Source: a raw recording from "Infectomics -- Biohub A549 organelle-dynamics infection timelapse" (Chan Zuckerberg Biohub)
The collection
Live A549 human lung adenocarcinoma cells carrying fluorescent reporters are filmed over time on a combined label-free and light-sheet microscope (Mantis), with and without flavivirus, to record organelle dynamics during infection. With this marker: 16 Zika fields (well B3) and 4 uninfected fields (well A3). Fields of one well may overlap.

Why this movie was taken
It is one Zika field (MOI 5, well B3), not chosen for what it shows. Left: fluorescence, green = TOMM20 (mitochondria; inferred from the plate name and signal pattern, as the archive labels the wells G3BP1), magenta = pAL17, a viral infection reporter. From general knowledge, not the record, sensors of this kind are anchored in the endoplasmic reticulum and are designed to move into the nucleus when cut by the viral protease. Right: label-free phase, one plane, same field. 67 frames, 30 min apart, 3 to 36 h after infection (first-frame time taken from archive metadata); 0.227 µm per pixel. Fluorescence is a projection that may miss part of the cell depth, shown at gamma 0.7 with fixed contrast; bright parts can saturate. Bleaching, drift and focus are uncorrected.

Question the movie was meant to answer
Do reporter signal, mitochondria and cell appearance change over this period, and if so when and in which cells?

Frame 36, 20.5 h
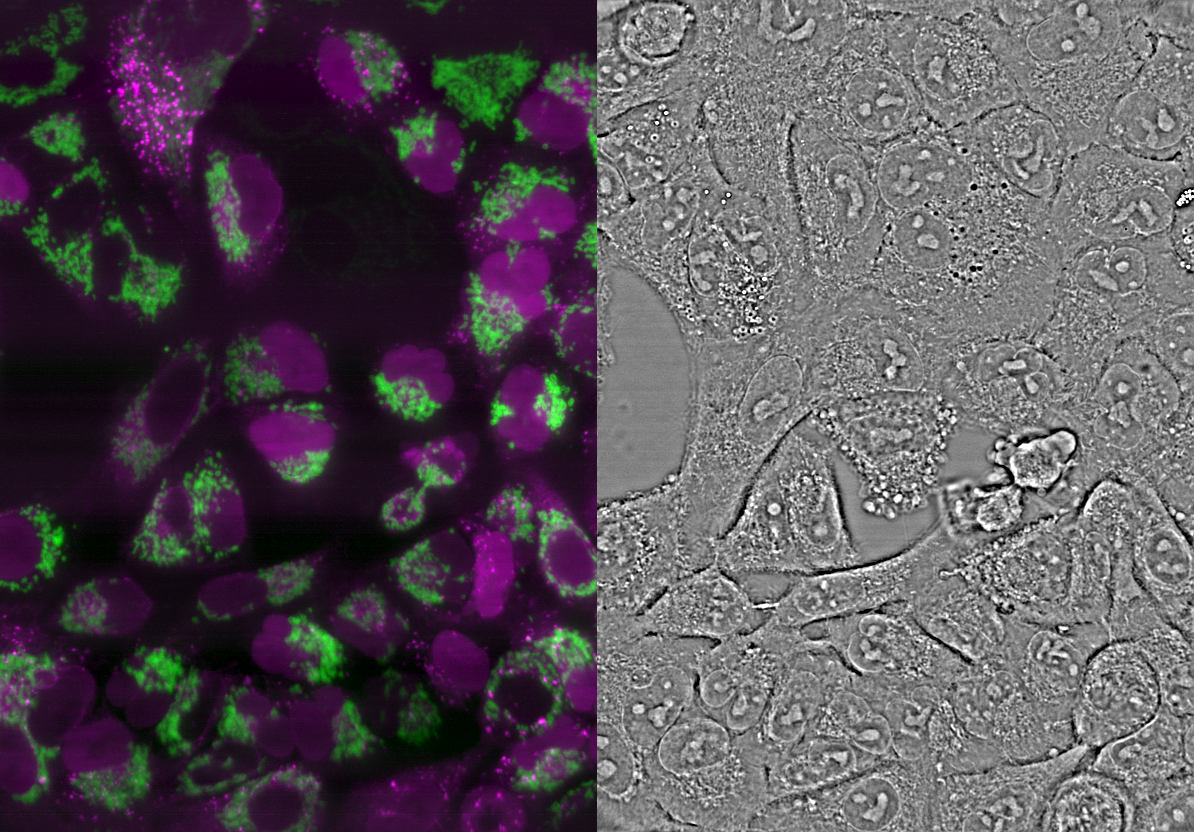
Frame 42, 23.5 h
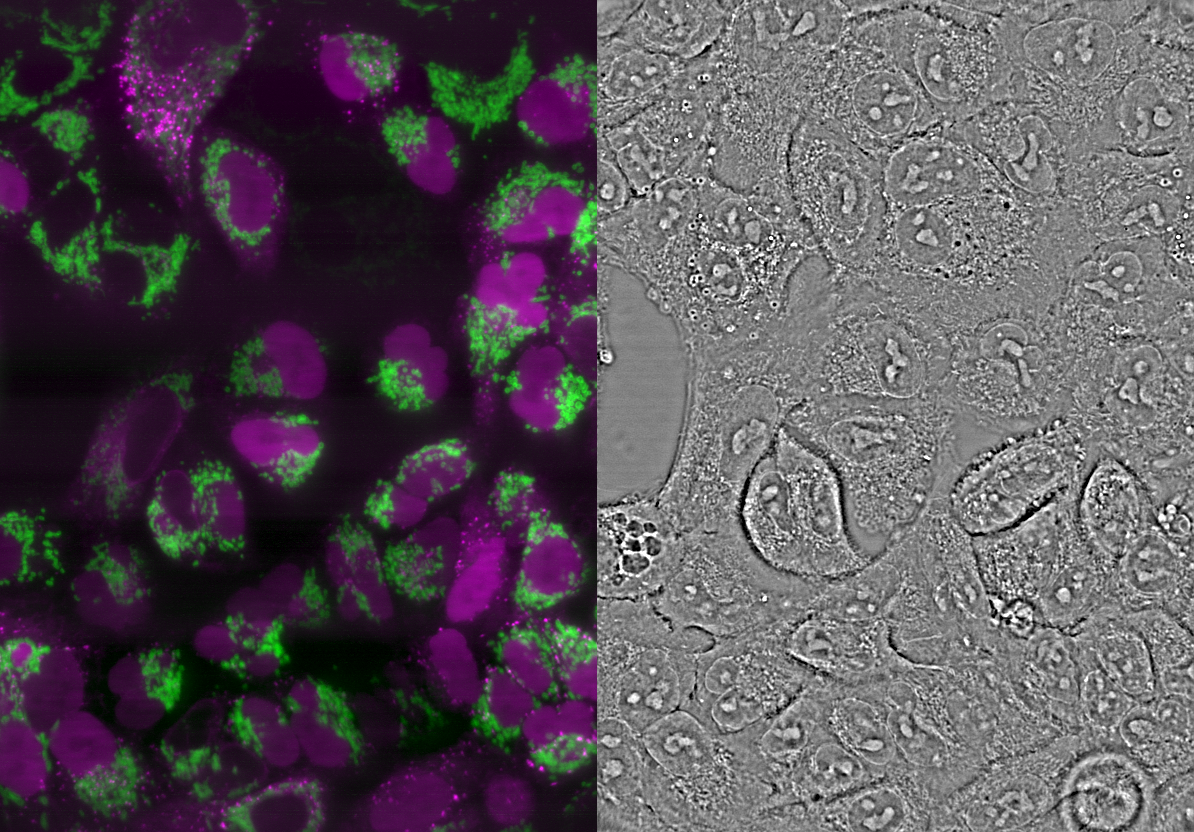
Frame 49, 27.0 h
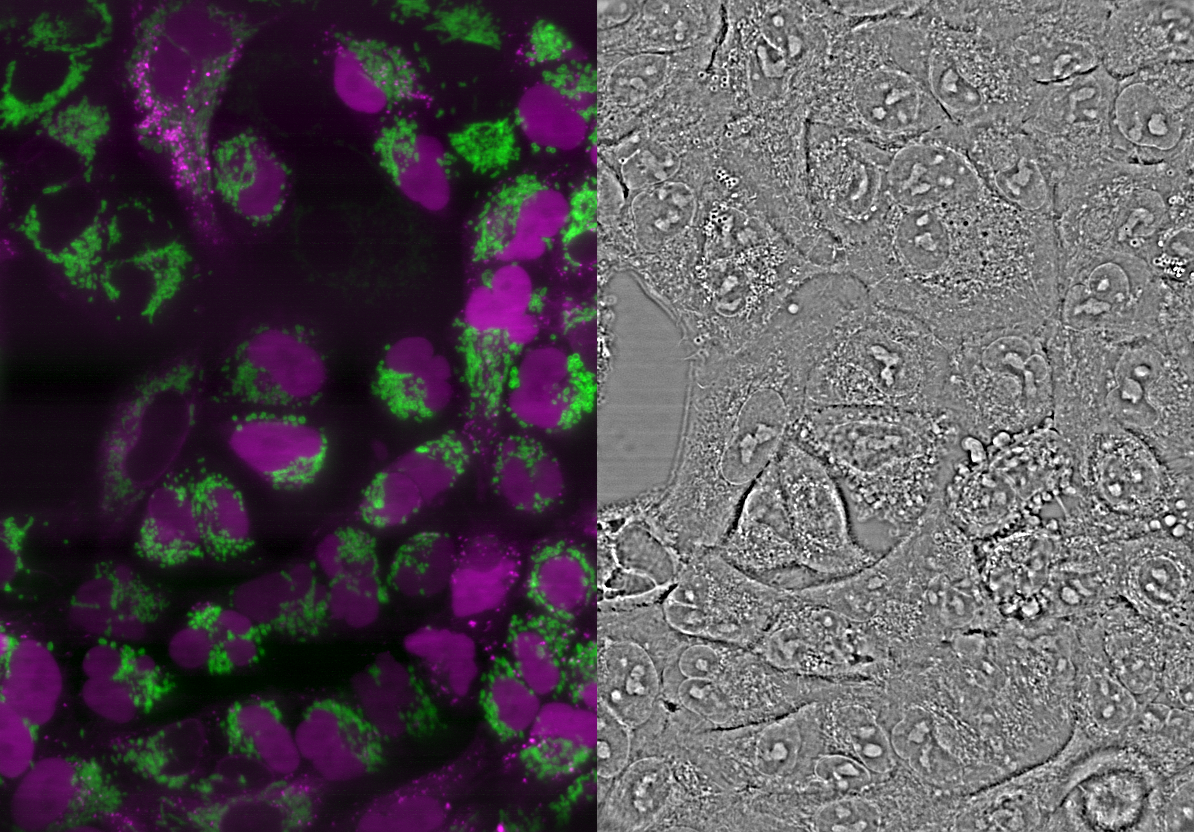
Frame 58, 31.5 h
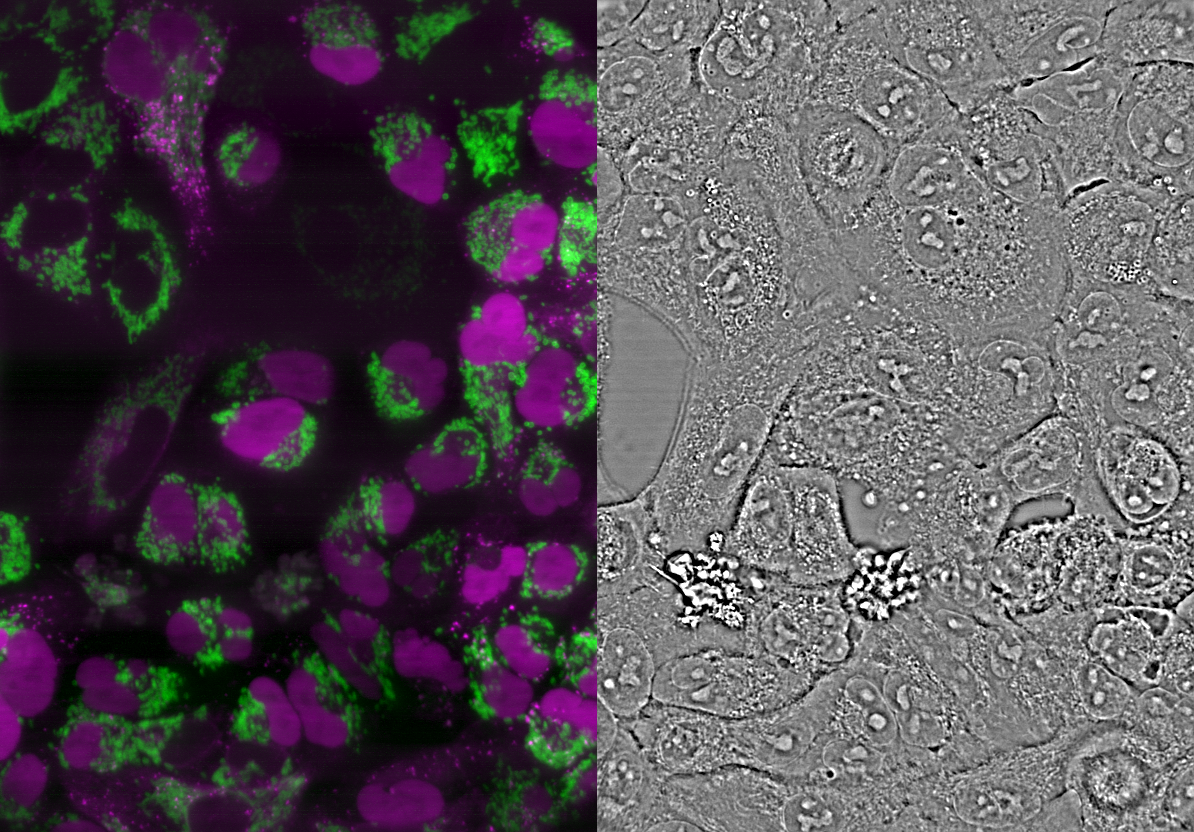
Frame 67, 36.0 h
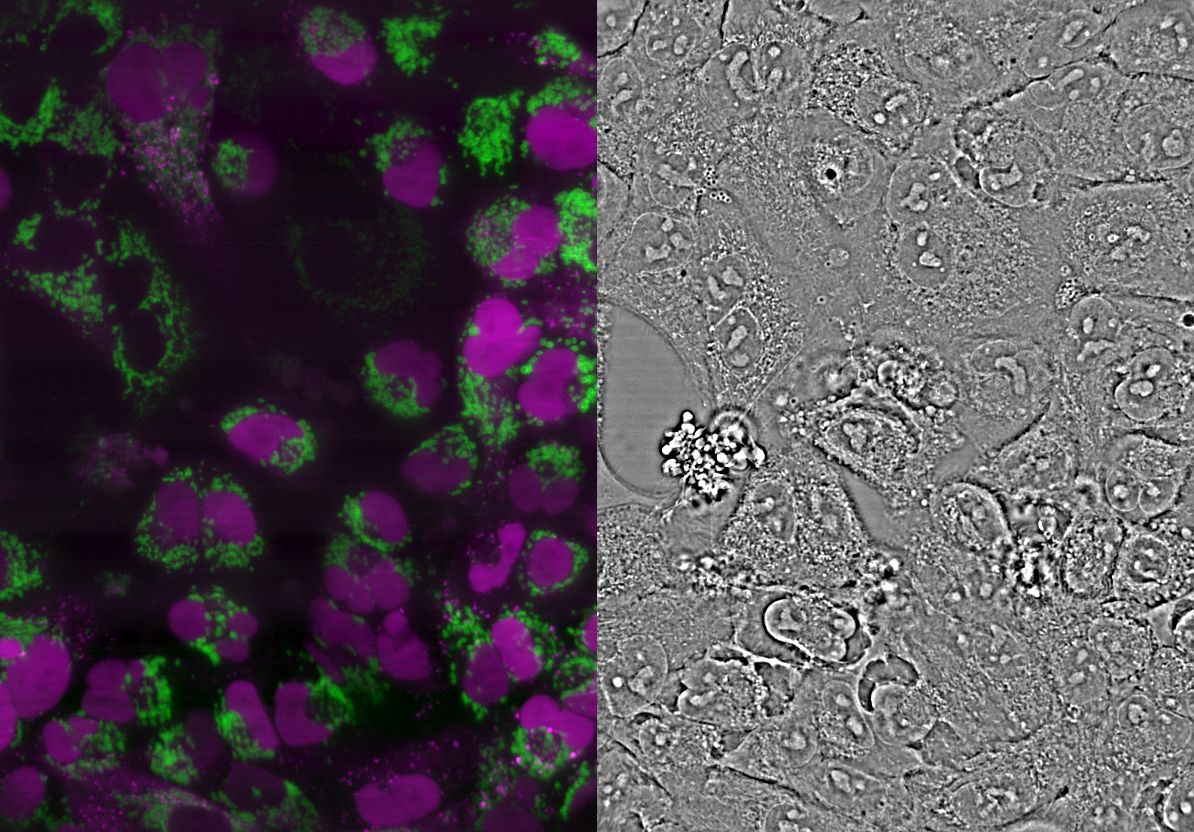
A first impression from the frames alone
Cell deaths are clustered in space and follow one another at about hourly intervals. The frames show five collapses between about 29 and 34 h: below the gap by 30 h, its left neighbour by 31 h, the triangular cell's upper neighbour by 32 h, a right-hand cell by 33 h and the elongated cell by 34 h. All lie in one neighbourhood, while the upper and right-hand parts of the layer, rich in brightly filled nuclei, lose no cell visibly. The notes treat death cell by cell and do not discuss this clustering. Inference: a local cause is possible, such as signals from dying cells, weak adhesion at a gap edge, shared lineage or locally earlier infection. Five events in one field could also cluster by chance.

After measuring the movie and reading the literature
Clustered cell deaths show no sign of spreading
Five cells in one region of a Zika-infected field die within four and a half hours, but the deaths do not pass to the nearest neighbours, the first two are sisters born ten hours earlier, and the grouping is no tighter than chance once distance to bare patches is allowed for.

What is missing comes first. Clustering across the 16 Zika fields was not tested, because my collapse detector also fired on dividing cells; nor was conversion time per cell. In this one field, the clustering test that allows for bare patches came out negative.

The deaths are real. All five reported cells collapse between 29.5 and 34 h, 1 to 1.5 h apart. Blebbing and loss of both fluorescent signals coincide. The phase image is one plane and the fluorescence a projection at 30 min intervals: these could hide a death out of plane, but would not produce five lasting collapses seen in both channels. They do limit the brightness comparisons.

Taken plainly, the five lie closer together than random sets of the 52 nuclei (52 against 88 um, p=0.020), a pattern tested after it was noticed. Compared only with the 22 nuclei as near a gap, they do not (p=0.35). Dying cells are nearer gaps (p=0.008), but the gaps were marked by hand with the deaths known, and they lie in the same neighbourhood, so edge and location cannot be told apart. Seventeen of those 22 cells survive. In another Zika field no cell lining a large gap collapses in frames 52-67.

Nor does death pass from neighbour to neighbour. Successive deaths are 59 um apart on average; 88% of all possible orders are as short or shorter, and at each step 13 to 19 survivors lay nearer a corpse than the next victim did. A diffuse local signal is not excluded.

Lineage explains one link. The first two victims are sisters from a division at 20.0 h, followed to their deaths 9.5 and 10.5 h later. It explains no more: the third and fifth victims show no division in sampled frames, and the fourth victim's probable sister survives. One sister pair of two agrees.

None of three other Zika fields shows a chain by eye; an apparent double death in one is a single binucleate cell. Neither do sampled frames of two uninfected fields.

The likeliest reading is individual death clocks in one predisposed neighbourhood, with small numbers. The nearest paper opened, on a Zika reporter in A549 cells, argues for cell-autonomous death (PMC5850402), although our fifth victim dies with a dark nucleus. Similar sister fates are known under cisplatin (PMC6299096) and a toxin (PMC6039982). What is left as new is one sister pair, an anecdote. The cause of the deaths is untested.

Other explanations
1. Gap edge, adhesion or tension: about 20%. For: dying cells nearer gaps (p=0.008) and clustering vanishes in the gap-matched draw. Against: 17 of 22 equally near cells survive, including the triangular cell and the nuclei pair at the same gap; no cell along the large gap of 001002 collapses in f52-67; B is 43 um from a gap; the measure is partly circular.
2. Locally earlier or heavier infection: about 12%. Nuclear reporter at f53 does not separate dying from surviving cells (p=0.38); E's nucleus stays dark to its death. Time of conversion was not measured per cell. TOMM20 around dying cells is lower (p=0.013, uncorrected), confounded by shading bands and expression.
3. Signals from dying cells: about 8%. For: E collapses beside B's debris. Against: the order test (88% of orders as short) and 13-19 nearer survivors at each step. A diffuse signal over the whole area is not excluded.
4. Light damage: the whole field is lit, but dose was not measured.

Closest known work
Nearest: PMC5850402 (opened, passages), a Zika protease reporter in live A549 cells. More than 50% of converted cells die within 16 h of nuclear translocation, unconverted neighbours rarely do; it argues for cell-autonomous death. Same cells, virus and kind of reporter; no clustering or lineage analysis in the passages read. E, which dies without a filled nucleus, does not fit its usual pattern.
PMC6299096 (opened, passages): HCT116 under cisplatin; sisters share fate about 80% of the time, unrelated cells at similar distance do not. Differs: drug, not virus.
PMC6039982 (opened, passages): A549 under yessotoxin; sisters tend to die by similar modes. Differs: toxin.
PMC6303304 (not opened): sister correlations under chemotherapy. PMC11308913 (not opened): ERK waves from apoptotic cells.
Left as new: only one Zika-infected sister pair dying 1.0 h apart, an anecdote. No paper found on sister timing or clustering of Zika deaths in a short search.

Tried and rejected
Automatic collapse detector (local phase SD): fired on mitotic cells and textured edges in every field, uninfected included, so not used for counting; hence no clustering test across fields. Nuclear reporter as predictor: p=0.38. TOMM20 as predictor: p=0.013, confounded, one of two tests. Lineage as an explanation of the whole group: rejected by C, D and E. Contagion by nearest neighbour: not supported. Conversion time per cell and fields not opened: not tested.

